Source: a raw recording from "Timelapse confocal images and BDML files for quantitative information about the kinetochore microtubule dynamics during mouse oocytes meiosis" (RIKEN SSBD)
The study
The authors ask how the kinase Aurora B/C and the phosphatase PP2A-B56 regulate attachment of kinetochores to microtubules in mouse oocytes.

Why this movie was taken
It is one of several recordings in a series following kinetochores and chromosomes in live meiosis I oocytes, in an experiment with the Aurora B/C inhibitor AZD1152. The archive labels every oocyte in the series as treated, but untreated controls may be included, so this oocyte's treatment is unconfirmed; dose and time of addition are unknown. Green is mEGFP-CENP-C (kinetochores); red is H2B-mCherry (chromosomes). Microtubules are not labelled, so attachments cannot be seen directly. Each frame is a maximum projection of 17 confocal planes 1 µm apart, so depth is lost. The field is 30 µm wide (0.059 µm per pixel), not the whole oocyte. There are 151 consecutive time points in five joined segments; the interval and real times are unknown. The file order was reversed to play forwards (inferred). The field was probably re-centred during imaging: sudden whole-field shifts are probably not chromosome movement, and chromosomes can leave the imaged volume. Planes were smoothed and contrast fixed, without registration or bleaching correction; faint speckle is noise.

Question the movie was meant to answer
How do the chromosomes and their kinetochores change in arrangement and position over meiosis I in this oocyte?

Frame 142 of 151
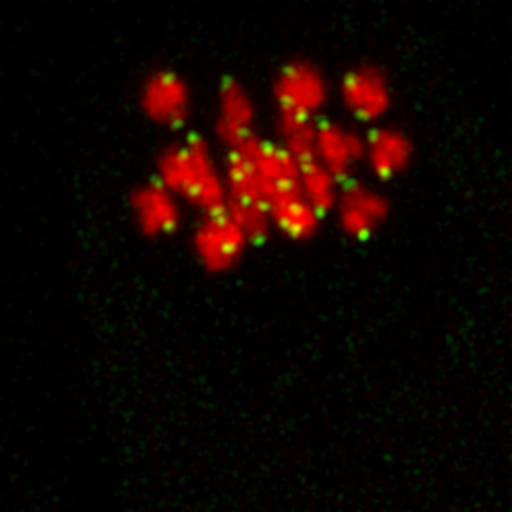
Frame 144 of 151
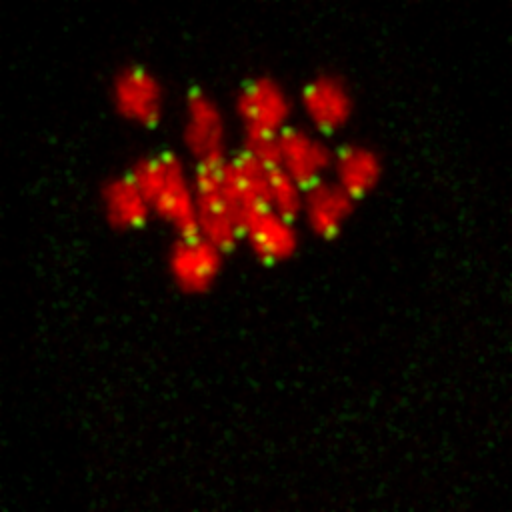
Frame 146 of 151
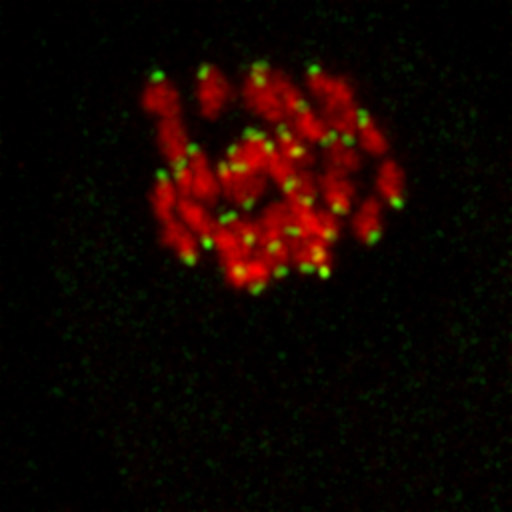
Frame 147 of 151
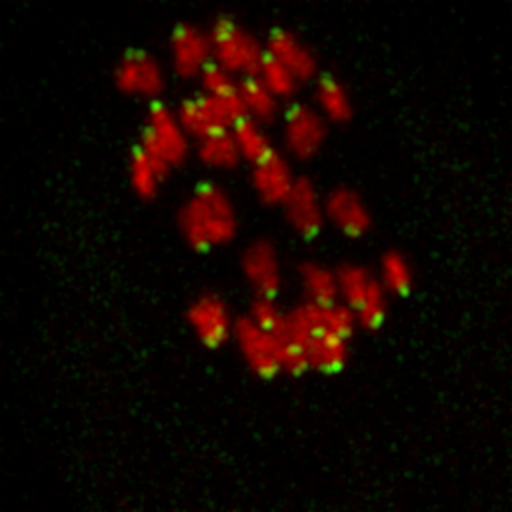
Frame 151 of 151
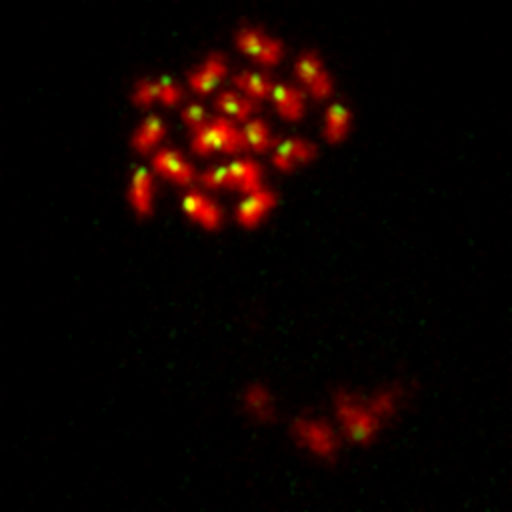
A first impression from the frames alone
Compact, low-stretch outliers behave as bioriented at anaphase onset. Through frame 145 the outliers are round with CENP-C about 2.2-3.2 µm apart. In frame 146 the left and upper-left ones are thinned to about 5 µm, and the right one has apparently parted into two bodies. At frame 147 most chromosomes have CENP-C leading toward a pole. Short CENP-C span was therefore a poor indicator of missing biorientation here. Possibilities are low-tension but end-on attachments, biorientation just before onset, or bivalents made resistant to stretch by chiasma number or position.

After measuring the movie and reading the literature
Short outer chromosome pairs can already be bioriented
In one mouse egg cell, four round, weakly stretched chromosome pairs at the edge of the group were already lined up with the division axis before division began, and two of the four could be followed as their halves went to opposite sides, so a short gap did not mean wrong attachment for those pairs.

The claim cannot be settled here: attachment, depth and treatment are all unmeasured. What can be counted is four outlying bivalents in one oocyte at one anaphase onset.

In meiosis I homologues are pulled toward opposite poles, and a long gap between their kinetochores is often taken as the sign that this has been achieved. The first reader saw round, short outliers that suddenly behaved as bioriented. That is in the pixels. At frame 145 the four measured 2.5-3.2 µm against 4.4-4.9 µm for two core pairs; at 146 they measured 4.5-5.4 µm against 5.6 µm for a core pair.

The interpretation is partly right. Short span was a poor guide in this oocyte, but the outliers were not silent beforehand. From 134 to 145 all 39 measurable pair-frames lay within 10° of the later anaphase axis; before that alignment was looser, with 13 of 59 pair-frames above 10° over the whole track. Their spans were above those of isolated prometaphase pairs (median 1.4 µm at frame 56 and 1.8 µm at frame 60), though one prometaphase pair reached 2.6 µm. Reading orientation together with span would already have suggested biorientation.

Opposite fates are clear for two of the four, L and R. The lower kinetochores of UL and UR fit both set movements. A late body between the sets at 147 resolved to opposite sides by 149, but which pair it belongs to is unknown.

Could the processing have made this? Maximum projection hides tilt, and may shorten any one pair; it would have to do so in four pairs at once. Smoothing and fixed contrast do not change spans of this size. The interval between frames is unknown, so "sudden" means one frame.

Other movies help little. L5 has one compact outlier that thins in the same single step as its anaphase, unmeasured. L9 and L10 divide abnormally or not at all.

The principle is known: oocyte anaphase is reported to follow attachment rather than bivalent alignment or tension (Lane 2012, seen only through), and a few misaligned bivalents do not delay meiosis I. One opened paper argues for a stronger checkpoint. The nearest opened paper describes stretched inner and unstretched outer pairs after Kif11 reduction, but judges the outer ones not bioriented and finds no such bias in controls. Left as new is a single oocyte in which short outer pairs were axis-aligned and at least two separated correctly. It is an ordinary case of a known kind, useful as a caution about span thresholds.

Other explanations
1. Biorientation only shortly before onset (about 0.15). For: UL and L lengthened from about 2.5 to 3.2 µm over 140-145; R and the bottom outlier were less aligned earlier; UL could only be followed from 141. Against: L, R and UR held the axis over most of 135-145.
2. Foreshortening in the projection as the whole cause (about 0.08). A 4.7 µm pair would need about 58° tilt to look 2.5 µm, in four pairs whose in-plane angle matches the axis. Unlikely, not excluded without z.
3. Wrong attachment corrected or resolved by chance during anaphase (about 0.07). For: two outliers lay 4-6 µm off the equator and a late body persisted at 147. Against: its halves went to opposite sides.
4. Weakened checkpoint or error correction from AZD1152. Compatible with the main explanation; untestable because treatment is unconfirmed.

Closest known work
Nearest opened: PMC12457643 (Kif11 haploinsufficient mouse oocytes). Same: inner pairs stretched, outer pairs not, scored by inter-kinetochore distance. Differs: there the outer pairs were read as not bioriented, merotelic attachment was favoured, anaphase was delayed or blocked, and controls had no inner-outer bias. What is left as new: one oocyte in which short outer pairs lay on the axis and at least two separated to opposite sides.
Not opened: Lane, Yun and Jones 2012 (title in a check, described), APC activation predicted by attachment, not bivalent alignment or tension; Kolano 2012, PMC3390881 (not in the collection; title only), checkpoint silencing without normal interkinetochore tension.
Also opened: PMC5665484, several misaligned bivalents do not change MI timing; PMC3898714, weak checkpoint response to a few misaligned chromosomes; PMC4507009, hyperstretched pairs, the opposite extreme; PMC3220673, one bivalent can hold the checkpoint in half-oocytes, which argues for a stronger checkpoint; PMC7072534, review on attachment versus tension; PMC7363986, vitrified oocytes with error-prone attachments.

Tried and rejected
- Matching 146 to 147 with one shift per set gave 14 (up) and 19 (down) of 38 spots. A control of random shifts reached 17, though its range included the true ones, and the average chance match within 12 px was 16%. The upper shift is therefore weak evidence and fates were claimed for two pairs only.
- Reading the 147 body as one unseparated outlier: it may instead be two halves of different pairs overlapping; left open.
- "Aligned within 10° throughout": true only from 134; dropped for earlier frames.
- Using frame 56 alone as baseline: frame 60 gives a higher one (1.78 µm), so the stretch ratio is about 1.4-1.9, not a single value.
- Tracking L5's outlier through onset: kinetochores could not be assigned.

